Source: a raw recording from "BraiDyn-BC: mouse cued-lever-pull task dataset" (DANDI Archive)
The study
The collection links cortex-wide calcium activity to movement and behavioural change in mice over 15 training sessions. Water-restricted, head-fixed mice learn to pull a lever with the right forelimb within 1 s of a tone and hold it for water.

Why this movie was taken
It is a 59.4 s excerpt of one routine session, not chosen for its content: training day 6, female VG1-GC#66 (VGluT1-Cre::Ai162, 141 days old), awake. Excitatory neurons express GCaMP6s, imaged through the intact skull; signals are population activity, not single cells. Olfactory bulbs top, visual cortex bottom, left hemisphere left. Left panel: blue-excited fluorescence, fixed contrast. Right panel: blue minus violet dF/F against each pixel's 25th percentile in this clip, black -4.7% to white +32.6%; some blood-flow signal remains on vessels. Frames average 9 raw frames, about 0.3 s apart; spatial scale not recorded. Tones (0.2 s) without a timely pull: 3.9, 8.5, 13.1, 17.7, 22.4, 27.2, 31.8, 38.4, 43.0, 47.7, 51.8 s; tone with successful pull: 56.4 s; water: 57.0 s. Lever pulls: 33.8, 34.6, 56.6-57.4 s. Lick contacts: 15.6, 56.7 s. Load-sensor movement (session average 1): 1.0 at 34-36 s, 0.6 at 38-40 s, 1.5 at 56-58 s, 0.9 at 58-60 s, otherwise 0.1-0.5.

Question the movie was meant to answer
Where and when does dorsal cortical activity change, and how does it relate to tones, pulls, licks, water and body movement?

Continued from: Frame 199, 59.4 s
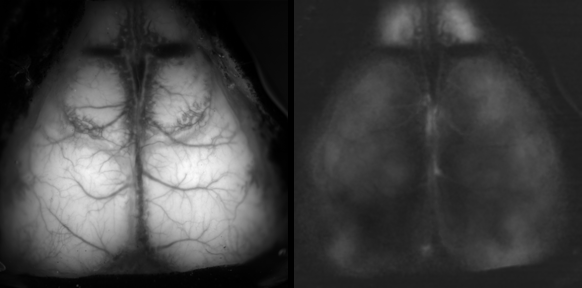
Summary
Excitatory neurons across the mouse dorsal cortex worked as a bilaterally coupled network that alternated between regional activity and brief shared events. GCaMP6s reported strong events at 1.5, 4.8-5.1, 9.9-10.2, 11.7, 14.4-14.7, 26.7-27.0, 28.8-29.1, 31.8-32.1, 33.9, 39.3, 41.1, 48.6 and 49.2-49.8 s. Most lasted about a second or less, consistent with brief shared drive through thalamic, callosal or arousal pathways. Their leading areas varied: frontal cortex dominated at 1.5 and 33.9 s, posterior cortex at 10.2, 14.7, 26.7, 28.8 and 49.2 s, and both poles at 41.1 s. Deep lows often followed, cortex-wide at 33.0, 42.0-42.3 and 50.4-51.0 s, probably combining reduced firing with residual blood signal.

Between events, paired patches in frontal, parietal, retrosplenial and visual cortex took turns, sometimes with left-right differences. Activity around pulls lasted longer: a frontal-led rise at the 33.8 s pull gave way to medial parietal patches, probably limb and trunk somatosensory cortex, at 34.5-34.8 s, and these patches stayed high from 57.0 to 57.9 s. By 59.4 s the parietal response had faded, leaving weak frontolateral activity and bright olfactory bulbs.

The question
The movie answers this partly. Where and when activity changes is clear, but its causes are not. Tones gave no fast, consistent response. Broad rises began about 0.9, 1.4, 1.3 and 1.6 s after the tones at 3.9, 8.5, 13.1 and 27.2 s, with different leading areas, but little followed the 17.7 and 51.8 s tones, and other events had no tone just before them (1.5, 11.7, 26.7, 41.1 s). Averaged over the 11 missed tones, cortex rose about 2 percentage points at 0.6-1.8 s, no more than random timing gives in about 7% of shifts, so a slow tone effect is neither shown nor excluded. Body movement has the best-supported link: medial parietal activity followed the load sensor across 2 s periods (rank correlation about 0.7, and about 0.6 without the pull periods), with clear patches at 34.8, 39.6 and 57.0-57.9 s. Those at 0.0 s came with only modest movement. No clear left-sided motor focus marked pulls. With one success and two licks, pull, lick and tone effects cannot be separated; the 57.0 s rise began too early for water to trigger it.

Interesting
First, abrupt bilateral events (9.9, 28.8, 41.1, 49.2 s) arose with little recorded movement and during a run of missed tones. Similar brief events appear in another mouse of this line recorded at rest without tones, so they need no task; synchronised quiet-wake activity is a good candidate. Interictal-like discharges, known in some GCaMP6 lines, favour anterolateral cortex and are usually absent from visual cortex [PMC5604087], so they suit the 1.5 s burst better than the posterior events. That the events occur is fairly certain; their cause is not. Simultaneous electrical recording, pupil and face video, and littermates with another indicator would test this.

Second, the olfactory bulbs brightened after several cortical events (2.4, 6.0, 41.7 s), but not after 26.7 s, and also rose alongside cortex at 39-40 and 57-58 s. Over the clip their relation to cortex is weak. Sniffing might link bulb activity to changing brain state, with low confidence; recording respiration across many events would test it.

Third, lows were often deepest where the preceding event was strongest (after 1.5, 14.7, 26.7, 41.1 and 49.2 s), but not after 10.2 s, and visual cortex also sank at 37.8 s with no surge before it. Lasting suppression or raised blood volume could explain the first pattern, brief withdrawal of drive the second. Left visual cortex went from deeply low at 40.8 s to strongly active at 41.1 s, so such lows need not prevent recruitment. Electrical recording with independent haemoglobin imaging could separate these causes.

